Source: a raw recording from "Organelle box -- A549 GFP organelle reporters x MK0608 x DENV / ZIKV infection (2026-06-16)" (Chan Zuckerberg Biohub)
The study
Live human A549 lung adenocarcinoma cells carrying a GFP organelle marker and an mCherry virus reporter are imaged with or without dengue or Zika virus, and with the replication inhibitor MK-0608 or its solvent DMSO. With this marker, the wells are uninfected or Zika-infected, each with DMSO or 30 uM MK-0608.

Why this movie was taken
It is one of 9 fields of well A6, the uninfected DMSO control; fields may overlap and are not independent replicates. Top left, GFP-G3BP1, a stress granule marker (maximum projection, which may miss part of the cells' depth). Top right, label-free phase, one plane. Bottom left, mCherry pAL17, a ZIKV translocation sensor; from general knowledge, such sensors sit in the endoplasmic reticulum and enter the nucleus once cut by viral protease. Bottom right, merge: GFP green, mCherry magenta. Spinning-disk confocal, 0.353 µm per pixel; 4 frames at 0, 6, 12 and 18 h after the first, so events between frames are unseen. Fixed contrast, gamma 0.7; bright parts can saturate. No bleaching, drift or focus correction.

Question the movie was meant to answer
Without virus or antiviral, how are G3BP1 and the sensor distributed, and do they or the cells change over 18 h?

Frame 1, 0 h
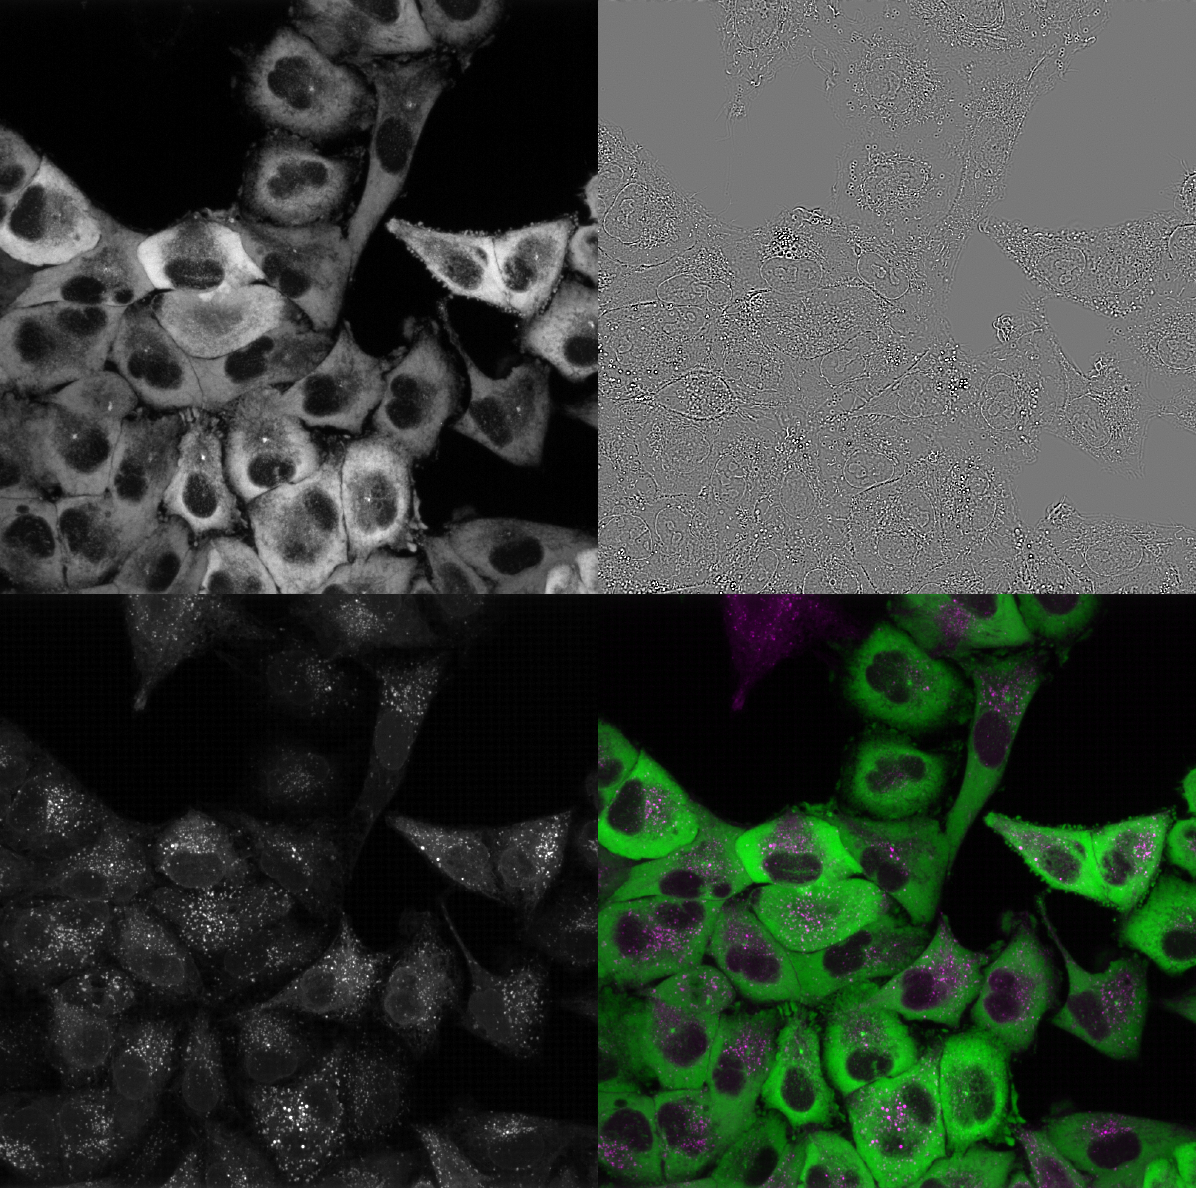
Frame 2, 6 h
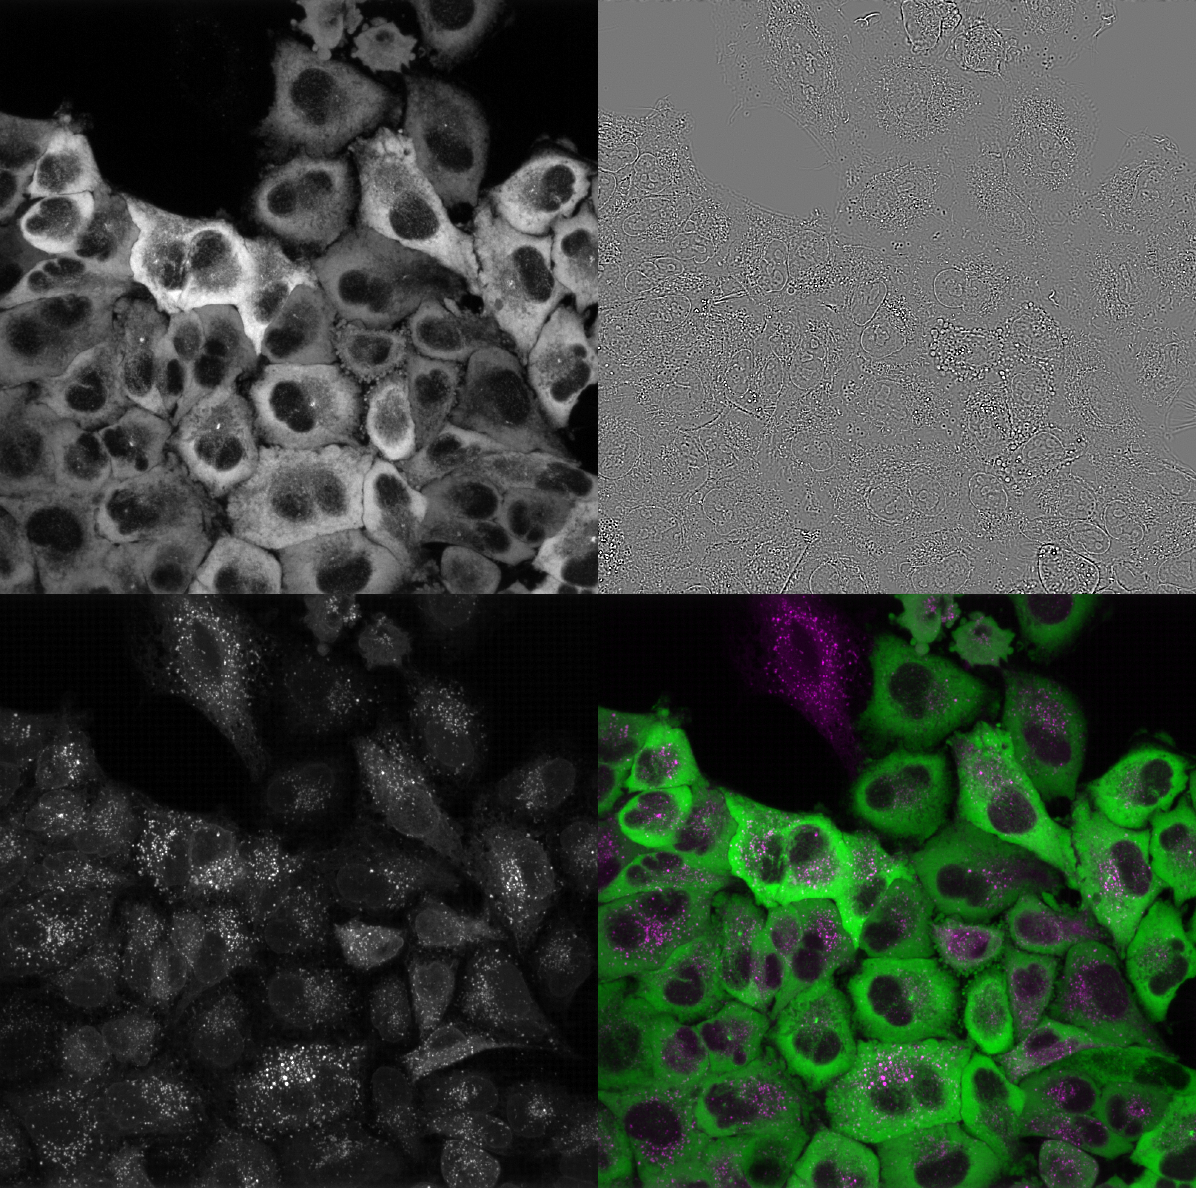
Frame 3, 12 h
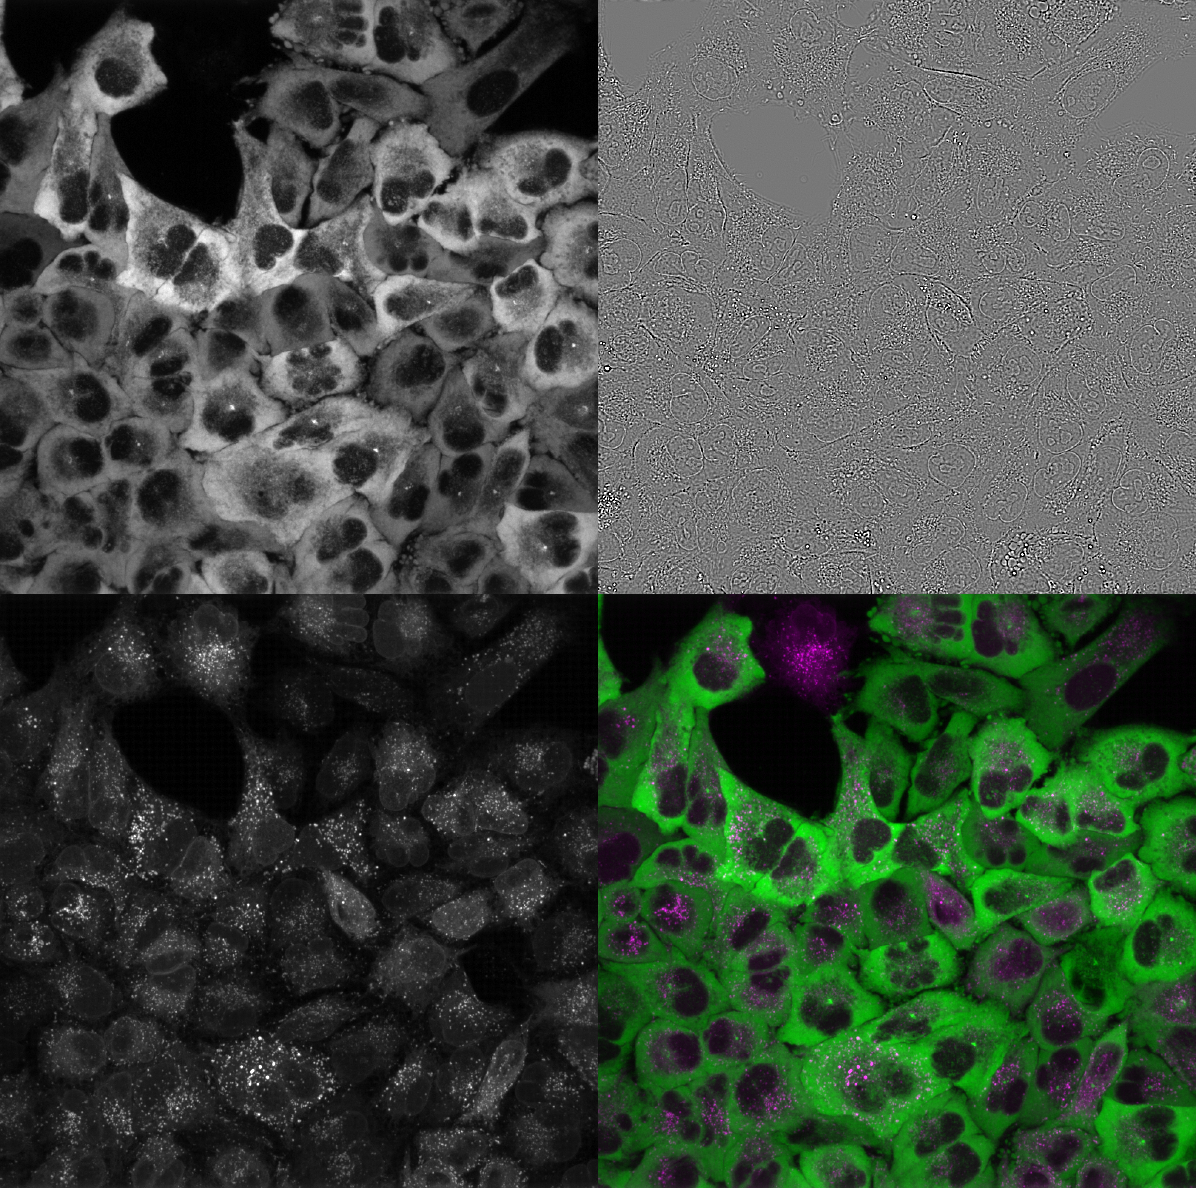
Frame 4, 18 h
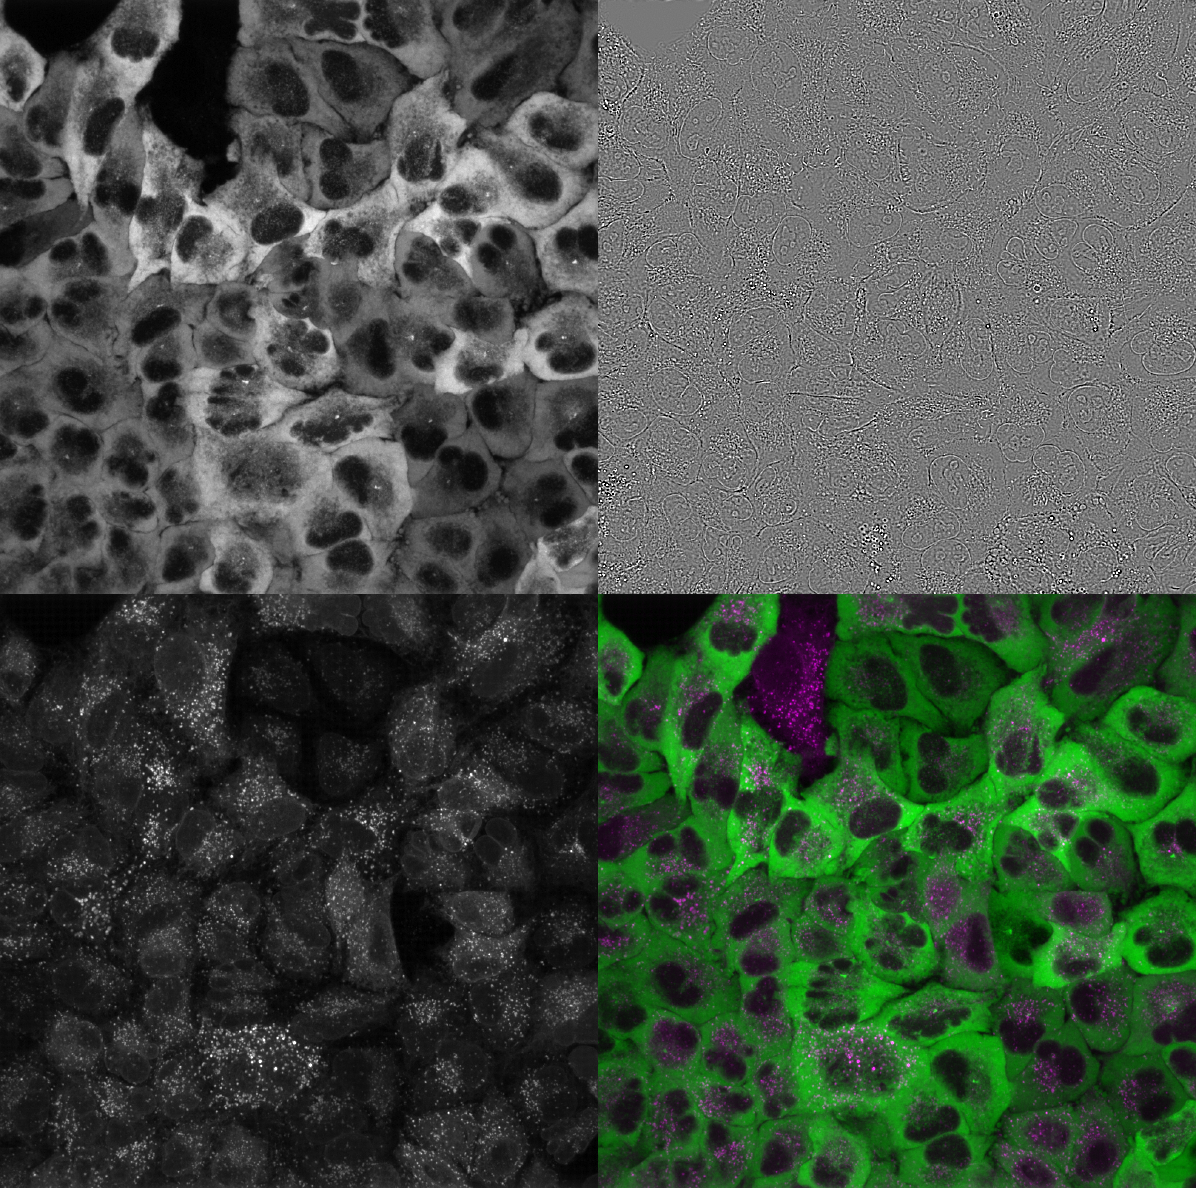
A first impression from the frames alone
The two blebbing cells may have respread into the cells with the comb-like and lobed nuclei. Seen: at 6 h two small, rounded, spiky cells with little G3BP1-free nuclear area sit side by side at the upper margin. At 12 h two G3BP1-free nuclei, one comb-like and one lobed, lie at nearly the same places and spacing. A similar pair is still there at 18 h, while the nearby GFP-poor cell shows that the view has not shifted much. The notes called the blebbing cells unrecognisable. Inference: these could be daughters or reattaching cells that spread with misshapen nuclei, so some combs could arise in the hours after rounding, for example from abnormal mitotic exit, and then last at least 6 h. The match rests on position alone, so neighbours moving in after the small cells died remains possible. This would be a different route from the reversible lobing proposed for the GFP-poor cell.

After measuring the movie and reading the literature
Rounded cell pair probably respread with lobed nuclei
In one uninfected field, two small knobbly cells at 6 h are probably the same two cells that lie flat with finger-like and lobed nuclei at 12 and 18 h, but of six other rounded or dividing cells or pairs whose outcome could be followed only one clearly gave two lobed nuclei, so a cause in cell division is untested.

The cause is untested: there is no DNA marker, frames are 6 h apart, and divided and undivided cells could not be compared. What follows concerns one pair of cells.

Cells round up to divide, may bleb as they split, then flatten while the nucleus reforms (established knowledge). The first reader asked whether two small spiky cells at 6 h became the cells with comb-like and lobed nuclei at 12 and 18 h.

The description holds. At 6 h the G3BP1-free spots are 69-155 px, against 1032 and 1714 px in two neighbours. At 12 h a spread pair occupies nearly the same place, one nucleus in fingers and one lobed (solidity 0.83); at 18 h they measure 0.74 and 0.75, both cut by the edge. The sensor outlines the fingers, so projection of the GFP did not invent them. Projection and fixed gamma can still alter apparent nuclear area and GFP level, and overlapping cells may blur edges.

For identity, a cell with a smooth visible nucleus lies there at 0 h and is not seen at 6 h. Sensor level is high in it and in the pair (10.9-23.5) and low in nearby boxes (2.5-7.7). Against it, GFP differs within the pair at 12 h (43.5 versus 80.7), the sensor level is shared with about a quarter of the nuclei, lobed shapes are common (21-31% of segmented objects below 0.80, false objects included), and small round bodies lie nearby. I put identity at about 80%.

Does division cause the shape? Of six other followable rounded or mitotic events in five uninfected movies, one gave two clearly lobed daughters (B6_2, with MK-0608, at 6, 12 and 18 h), one gave a lobed and a notched nucleus (A6_3), and four gave mainly oval nuclei, two of them less surely assigned. At least four more were lost. Rounding and respreading therefore do not usually lead to lobing here, and nothing shows that divided cells are lobed more often than others. Abnormal mitotic exit is the leading explanation at about 45%; interphase deformation in the unseen hours follows at about 35%.

No paper accompanies the record. The closest opened paper reports abnormal nuclei soon after mitosis in 5 of 89 untreated cells and 27 of 82 after CTCF loss, and calls mitotic failure a well-known cause. Another finds that nuclear blebs typically form in interphase within 12 h of mitosis and often persist, which fits the rival equally. What remains new is one or two A549 examples. Ten-minute imaging with a DNA label would decide.

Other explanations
1. True sisters, but lobes formed in interphase by cytoskeletal force or crowding: about 35%. For: unseen hours; some nuclei elsewhere change shape with no seen rounding; a multi-lobed B6_6 nucleus seen at 0-12 h looks altered at 18 h. Against: both lobed beside smoother neighbours.
2. The rounded pair died or left and other cells moved in: about 15-20%. For: lobed nuclei are common, unequal GFP at 12 h, round bodies nearby, one B6_6 round cell vanished. Against: sensor and place match; the cells directly below are clearly dimmer in sensor.
3. Stressed or reattaching cells that had not divided: about 10%. For: spiky outline, no chromatin marker. Against: candidate mother at 0 h, tiny G3BP1-free spots, and a similar rounded pair respread in A6_0.
4. Artefact: below 3% for the lobes themselves (rims in the second channel).
Rivals overlap, so the figures need not sum to 100%.

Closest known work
Nearest: PMC12157408 (opened), live DNA imaging, nuclear circularity 1.5 h after anaphase; below 0.85 in 5/89 untreated and 27/82 after 3-day CTCF loss. It states that mitotic failures are well known to give abnormal nuclear shape. Same: misshapen nuclei after division, occasionally in untreated cells. Differs: DNA label, a known perturbation, and seen division.
PMC13761373 (opened): nuclear blebs typically form within 12 h of mitosis, many last to the next mitosis. Same timing and persistence; differs as these form in interphase and are blebs, in MEF and HT1080 cells. It supports rival 1 as much as the preferred reading.
PMC4350100 (opened): YB-1 knockdown in HeLa gives lobulated nuclei through faulty reassembly at telophase; differs by perturbation.
PMC12669695 (opened): Aurora A inhibition bends segregated chromosomes and gives misshapen nuclei; differs by perturbation.
PMC13672370 (opened): mitotic slippage gives soft nuclei deformed by microtubules; differs as no division follows.
PMC2851613, PMC7502055 (abstracts only): persistent micronuclei or buds after mitosis.
Left as new: only one or two unperturbed A549 examples.

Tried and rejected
Whole-image phase correlation: unreliable in phase, confounded by cell movement in fluorescence. GFP as a lineage tag: inconsistent, and against sisterhood at 12 h (43.5 versus 80.7). Field-wide lobing by solidity: no clear trend, segmentation includes gaps between cells and was not validated. Scoring all divisions: several daughters not assignable after 6 h, scored by one reader who knew the question. Searches on A549 lobulation and polar blebbing gave nothing direct. An earlier draft said no debris was visible; round bodies near the pair at 12 h make that unsafe.

